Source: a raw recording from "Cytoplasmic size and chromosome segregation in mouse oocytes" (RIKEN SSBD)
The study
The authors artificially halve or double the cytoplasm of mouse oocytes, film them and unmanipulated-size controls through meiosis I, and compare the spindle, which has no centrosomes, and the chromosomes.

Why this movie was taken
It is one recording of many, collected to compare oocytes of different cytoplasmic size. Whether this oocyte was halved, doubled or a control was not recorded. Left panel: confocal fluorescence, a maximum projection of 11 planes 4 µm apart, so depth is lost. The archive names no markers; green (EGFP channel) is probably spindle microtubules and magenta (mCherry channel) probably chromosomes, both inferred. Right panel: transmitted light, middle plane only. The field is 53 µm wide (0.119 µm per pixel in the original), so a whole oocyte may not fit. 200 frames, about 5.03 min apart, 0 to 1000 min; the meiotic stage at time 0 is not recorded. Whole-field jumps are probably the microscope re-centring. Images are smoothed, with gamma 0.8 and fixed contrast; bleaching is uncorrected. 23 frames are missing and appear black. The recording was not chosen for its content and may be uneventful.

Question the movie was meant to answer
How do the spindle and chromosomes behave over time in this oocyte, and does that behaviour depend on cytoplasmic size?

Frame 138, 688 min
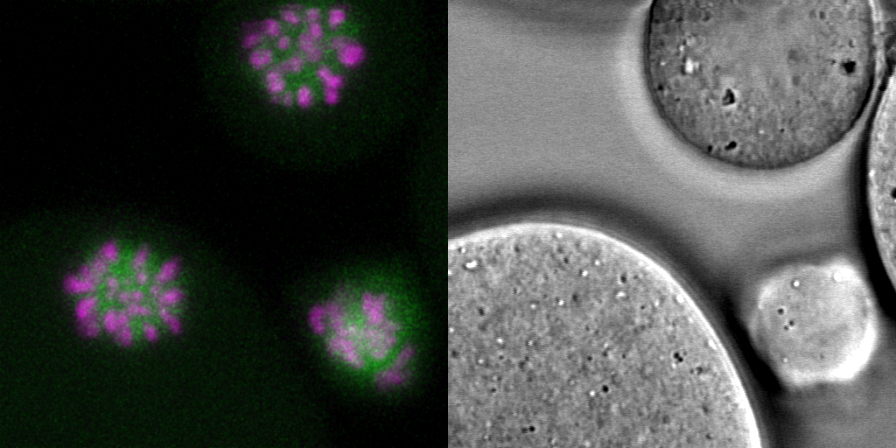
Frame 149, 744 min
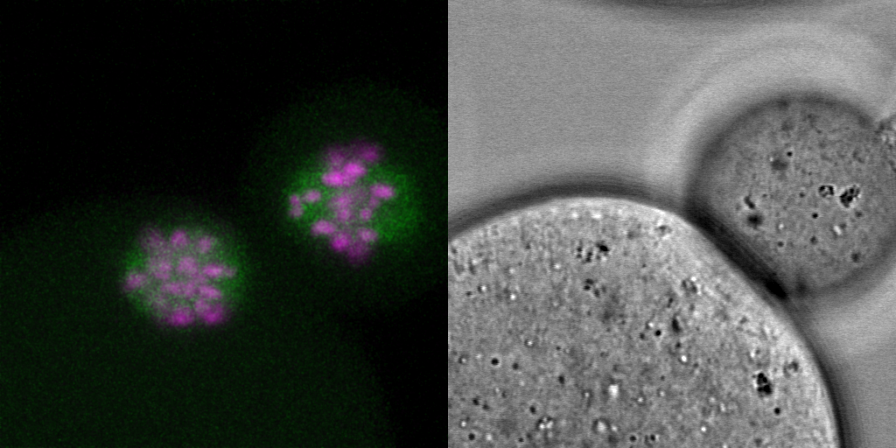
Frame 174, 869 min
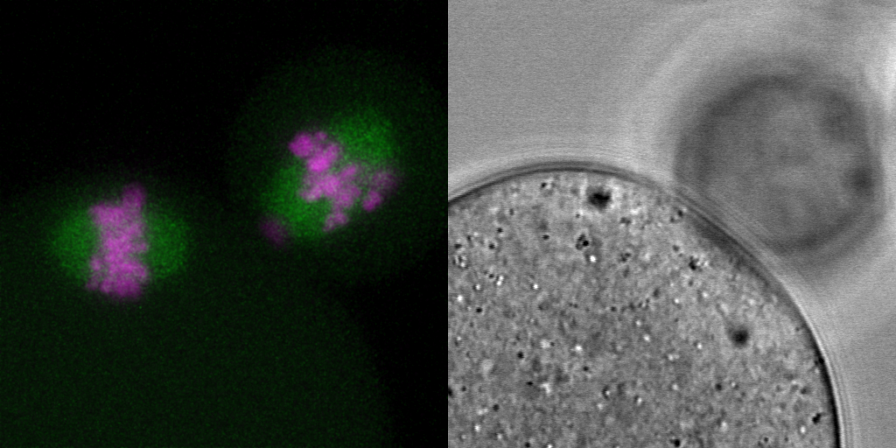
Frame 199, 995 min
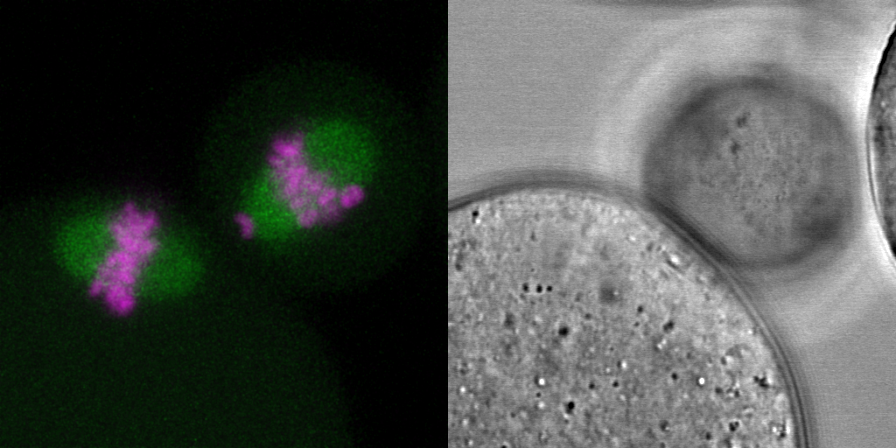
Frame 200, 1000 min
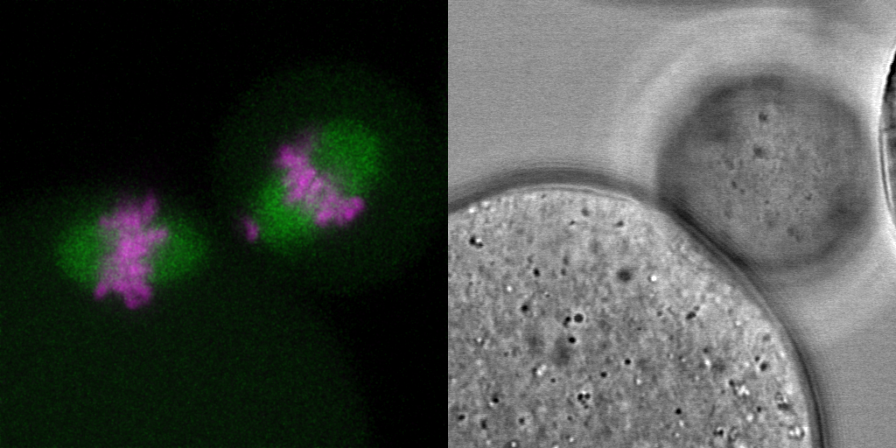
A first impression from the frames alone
One chromosome or small group stays at a spindle pole for over 4.5 hours and may have been outside the set since 653 min. Seen: a small chromosome body lies near or beyond one pole, about 10 µm from the band, from 729 to 1000 min while most chromosomes hold a ragged band. A dim body already sat outside the rosette at 653 min (frame 131), but continuity is not shown because an end-on view would hide it against the plate. At 799 min (frame 160) a fainter small body lies between the outlier and the plate. At 940 min (frame 188) the outlier looks two-lobed, like a dyad or a chromatid pair. Inference: lasting polar attachment, weak congression or a prematurely separated chromatid could explain it. Persistence through rolling argues against simple projection.

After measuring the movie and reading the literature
One chromosome parked at a polar body spindle pole
In one polar body (the small cell an egg casts off) that had built its own egg-like spindle, a small chromosome body stayed just outside one spindle pole for about four and a half hours while most of the others stayed in a loose band at the middle.

What could not be tested comes first. There is no z-stack and no marker for kinetochores, cohesion or attachment, so the cause is open. There is one usable polar body, of unrecorded treatment. The shape test meant to show an intact dyad largely failed.

The small round cell at the end of this movie is a first polar body, but not that of the oocyte it touches. The right-hand oocyte cuts it off from about 417 min. The lower-left oocyte divides later and its own polar body leaves the field. So the pole facing the adjoining oocyte faces an unrelated cell.

The polar body, about 27 µm wide, builds a bipolar green spindle with a loose chromosome band. From 729 min a small magenta body sits at one end. It is detected in 42 of 47 readable frames, 43 of 47 on rerun, and in every readable frame from 764 to 1000 min. It lies a median 8.8 µm from the plate centre, just past the spindle's 8.0 µm edge. An axis found from green alone stays within 16 degrees of the body in 43 of 43 frames while it turns through 122 degrees. The neighbouring oocyte's spindle gives one hit in 47, which is the outlier itself touching it. Projection could hide or dim such a body, but could not create one that follows a pole.

Its nature is less certain. By eye it is bent or two-lobed in many chosen frames, yet two peaks are resolved in only 5 of 43, all at or after 899 min. Its flux is on the low side for a dyad. A dyad remains the simplest reading, but a single chromatid or a close pair is not excluded. Other chromosomes leave the band briefly while the pole body remains. A similar body is visible from 588 to 653 min, but end-on views break the link.

In another movie, chromosomes lying near the poles in prometaphase I joined the plate in roughly 100 min. Pole-side chromosomes are thus ordinary; what stands out here is the duration, in one cell.

The source abstract does not mention polar-body chromosomes and the full paper could not be read. Misplaced chromatids on mouse metaphase II spindles, some persistent, have been filmed in eggs (PMC9858517). I found no account in a polar body, but ten searches of an open subset cannot show absence. I rate this a real congression failure of a known kind, in an unusual cell.

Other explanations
(a) Single prematurely separated chromatid, 0.17: most frames show one peak (38 of 43) and flux is 1.6-5.3% of the plate, where a dyad should exceed about 5% because the plate is underestimated in a maximum projection; against it, two lobes in 5 frames and bent shapes by eye. (b) Two separated chromatids or two small chromosomes together, 0.15: fits two peaks appearing only at or after 899 min. (c) Different chromosomes taking turns, 0.07: others do leave the plate, but the pole body is still there then; gaps of 10-15 min leave some room. (d) Debris or another cell's DNA, 0.03: it follows the green axis through 122 deg. (e) Projection of an in-plate chromosome or display fault, under 0.02.
Could processing have made it? Maximum projection cannot place an in-plate body along the spindle axis at a steady 8-9 µm at many view angles; it can hide the body end-on, merge neighbours, shorten the distance and change brightness. Smoothing and gamma limit the lobe and flux tests. Nothing was averaged; 23 black frames only leave gaps.

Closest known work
Nearest: PMC9858517 (opened, passages): live mouse metaphase II eggs with partial cohesion loss; misaligned chromatids, about 62% realigned within 3 h in controls and about 31% without F-actin, and it cites earlier work on persistently misaligned chromosomes in meiosis II. Same: misplaced bodies on a metaphase II spindle, some persistent. Differs: perturbed eggs, not polar bodies; separated chromatids. PMC11442388 (opened, passages): mouse metaphase II; Aurora B/C inhibition misaligns chromosomes and chromatids; unperturbed single chromatids oscillate or stay in the plate and are not delayed near the pole. Differs: eggs, other treatment. PMC7253481 (opened, passages): spindle bipolarisation in meiosis II cytoplasm; one misaligned chromatid in an egg with extra Prc1. PMC6168559 (opened, passages): large polar bodies, not their later chromosomes. PMC2765619 (not opened; abstract opening seen): Bub3 in mouse oocyte segregation. Left as new: only the setting, a polar-body spindle, in one cell.

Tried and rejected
Went against my first reading: the objective two-peak test, 5 of 43 frames and 2 of 20 in focus, so 'V shape in most focused views' is withdrawn; plate-relative flux 1.6-5.3%, on the low side for a dyad; frame 131 candidate flux 6.4k, below the later range. Not usable: chromosome count. No sign of a weak pole: green half-spindle ratio 1.16 on the outlier side. Not possible: unbroken link from 653 to 729 min; repeats in other polar bodies. Detector hits in other movies checked by eye.

